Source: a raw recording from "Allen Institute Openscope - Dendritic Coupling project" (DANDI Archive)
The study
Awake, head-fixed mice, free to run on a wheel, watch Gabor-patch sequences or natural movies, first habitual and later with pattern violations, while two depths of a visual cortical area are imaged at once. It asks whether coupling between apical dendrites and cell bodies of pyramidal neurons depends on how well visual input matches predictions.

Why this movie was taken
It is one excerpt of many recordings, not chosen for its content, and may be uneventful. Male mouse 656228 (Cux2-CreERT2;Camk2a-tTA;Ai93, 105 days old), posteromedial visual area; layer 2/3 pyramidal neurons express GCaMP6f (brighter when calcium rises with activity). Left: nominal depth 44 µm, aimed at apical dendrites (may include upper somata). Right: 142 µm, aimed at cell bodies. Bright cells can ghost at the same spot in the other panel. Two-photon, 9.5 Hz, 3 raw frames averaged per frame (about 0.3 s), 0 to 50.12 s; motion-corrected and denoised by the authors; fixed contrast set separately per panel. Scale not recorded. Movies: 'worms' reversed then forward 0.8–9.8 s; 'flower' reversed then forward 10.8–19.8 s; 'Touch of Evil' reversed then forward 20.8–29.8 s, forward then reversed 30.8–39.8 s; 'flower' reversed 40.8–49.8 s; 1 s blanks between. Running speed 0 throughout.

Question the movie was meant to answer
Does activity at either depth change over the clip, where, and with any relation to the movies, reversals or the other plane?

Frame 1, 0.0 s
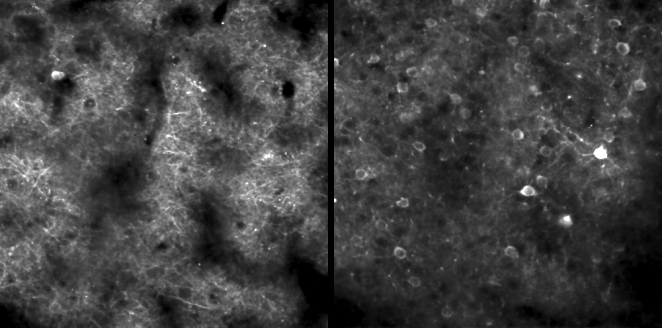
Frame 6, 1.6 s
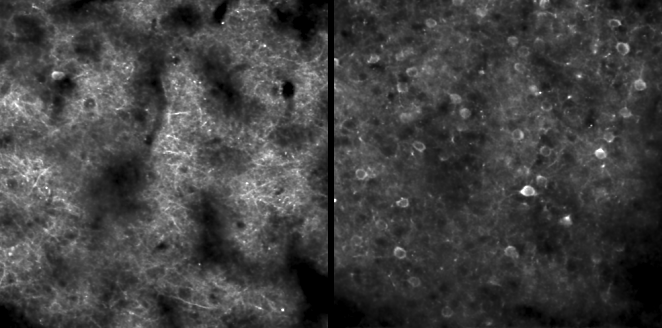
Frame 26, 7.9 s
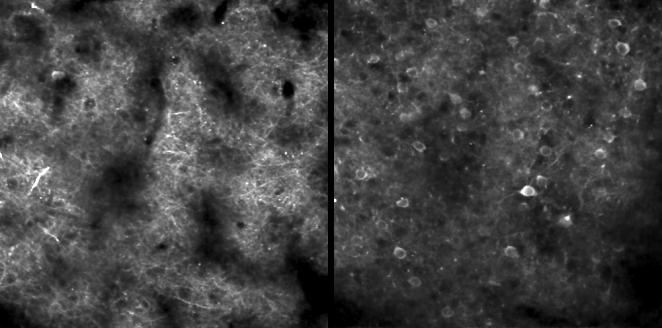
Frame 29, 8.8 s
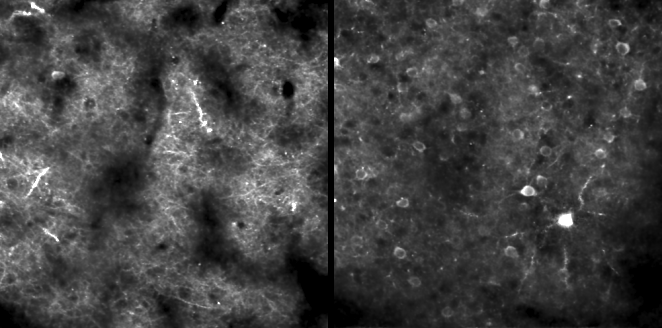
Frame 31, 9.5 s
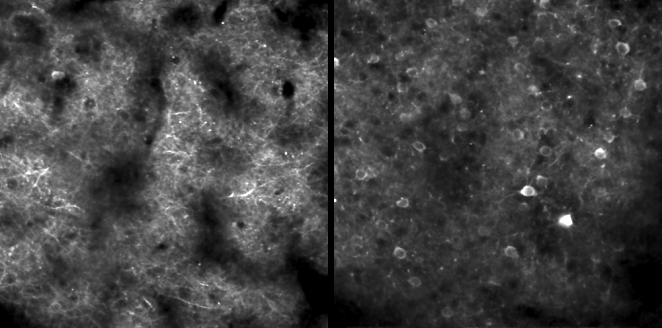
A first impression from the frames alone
The same two deep neurons fire in the same order near two movie ends, after the margin process. Seen: the soma that brightens modestly at 29.0 s occupies the same place as the one that burst at 8.8 s (B), an identity the notes do not make. In both presentations 1 and 3 the order is margin process, edge soma and B nearly together, then A: 7.9, 8.5 to 8.8, 9.5 to 9.8 s, and 28.4, 29.0, 29.3 to 29.6 s. A and B are also both decaying at 0.0 s, in a blank that probably followed an earlier movie. Neither repeats the event at the ends of presentations 2, 4 and 5. Inference: this could be a recurring sequence within a small assembly, or a shared slow drive reaching cells with different thresholds.

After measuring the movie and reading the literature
Neurons keep fixed moments in a 10-second cycle
Two mouse visual-area neurons lit up in the same order twice because they, with several neighbours, tend to fire at set moments of the repeating 10-second movie cycle, a pattern that fits shared timing better than one cell triggering the next, although what sets the timing is untested.

Limits first. The stimulus log that would identify the driver was not available, a session-wide jitter test cannot be run on 50 s clips, and unpicked units in the other four natural-movie clips do not show significant 10 s locking.

The order is real but thin. In 2 of 5 presentations the margin process, edge soma and B rise within half a second, and A follows B by 1.0 and 0.8 s. B is the same soma both times. There is no drift or repeated frame.

The first reader missed that much of the group returns every cycle. Margin process and edge soma fire in 5 of 5 presentations, 7.2 to 8.0 s after labelled onset, with small B events alongside. When each cycle is rotated independently, 7 of 10 followed features stay locked beyond chance, as do 15 of 60 unpicked units (3 expected; joint P = 0.004). Three of ten are not locked, the edge soma also fires at other phases, and A alone is marginal (p = 0.048).

The same positions were followed in both other movies of this mouse. Eight days earlier B peaks at 7.7 to 8.1 s in 5 of 5 presentations, two of them weakly. Ten features align with the main movie at -0.7 s (P < 0.001). Four days after the main session they align only after a common shift of 4.3 s (P = 0.001). Pixel maps did not confirm the shifted match, and with only the four named features the identity shuffle is not significant (P = 0.17), so a common group time is firmer than the order within it.

A chain from B to A is unlikely. B then A occurs four times over three movies, but in the earlier session B fires without clear A in 4 of 5 presentations, including its largest event, and in the later one A precedes margin and edge with no B. A shared drive, one of the reader's two suggestions, fits better. Its nature is untested: movie end and onset, content under wrong labels, or entrained pupil or arousal.

Averaging three frames and denoising can blur order by about a frame and cannot make a 10 s rhythm. Aligning the excerpt to the stimulus could, however, have produced the 4.3 s shift, the early timing and wrong titles; B and A saturation affects size only.

Nearest known, opened: PMC8397750, stable timed episodes with changing gain in V1. PMC10619982 reports movie-fields in AM-PM. What is left is common timing across differently labelled movies in one mouse, if the labels hold. No source paper was found.

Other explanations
1. Internal chain in which B or the group triggers A, about 8%. The test named by the first reader (A conditional on B, order reversals) can only be run on three 50 s clips; there it came out against. B to A with 0.7 to 1.1 s delay in 4 cases (main 1 and 3, rec_15984970 pres. 2, rec_15985042 pres. 3). B without clear A in 4 of 5 presentations of rec_15984970, including B's largest event. In rec_15985042 A rises at 31.6 s, before margin/edge at 32.6 to 32.7 s and with no B. Session-wide jittered deconvolution was not possible.

Sub-forms of the best explanation (overlapping with it, so not additive):
2. Responses to movie end and next onset with labels about 2 s late, about 30%. For: B to A delay is near the 1 s blank; timing shared across titles. Against: taken literally, events start 1 to 2 s before labelled movie end. Needed test, a screen-light marker, was tried and found nothing; it had no positive control, so it does not count.
3. Wrong or shifted labels or clip alignment, about 25%. For: common +4.3 s shift; differently labelled main 2 v 4 match (z = 5.9) while identically labelled pairs do not (rec_15985042 4 v 5 z = 0.0; rec_15984970 1 v 3 z = 0.6), though rec_15984970 1 v 4, same label, z = 3.4. Against: sparse data; no stimulus log.
4. Pupil, eye movement or arousal entrained to the cycle: untested, no eye data, about 15%.

5. Chance, about 10%: fair for the A-B pair (A lock p = 0.048 in main); unlikely for margin, edge and B.
6. Motion or crosstalk, about 3%: no drift, running 0, distinct cell shapes.

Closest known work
Nearest: PMC8397750 (passages opened). V1 L2/3 neurons fire precisely timed episodes in a repeated natural movie across weeks, with unstable gain. Same: fixed moments, varying gain, days-long persistence. Different: one identical clip, V1. Left as new: common timing across presentations labelled with different titles and directions, in PM, in one mouse, and only if the labels are right.

PMC10619982 (passages opened): 97% of thalamo-cortical neurons incl. AM-PM have movie-fields, also when immobile. Different: spikes, one movie, no cross-movie timing in the passages read.

PMC10849505 (passages opened): V1 L2/3 temporally specific activity in the grey period after trained sequences. Different: 1 s gratings, V1.

Abstract only, not opened: PMC13496207 (intrinsic timing in visual and parietal cortex); PMC8376248 (ensembles lasting weeks). PMC10860604: opened by keyword, no match, different question.

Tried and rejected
Screen-light marker in dim pixels: nothing usable, no positive control. Neuropil folding: no clear onset response. Similarity by label: same-title pairs not reliably more alike. Pixel-map match of main with rec_15985042: not significant. Period scan: 10.0 s best of 36 in 4 of 5 natural-movie clips, but the stricter joint rotation test is significant only in the main clip, so I no longer lean on the scan. The pooled Rayleigh test of a check used hand-selected peaks and is superseded by a check.

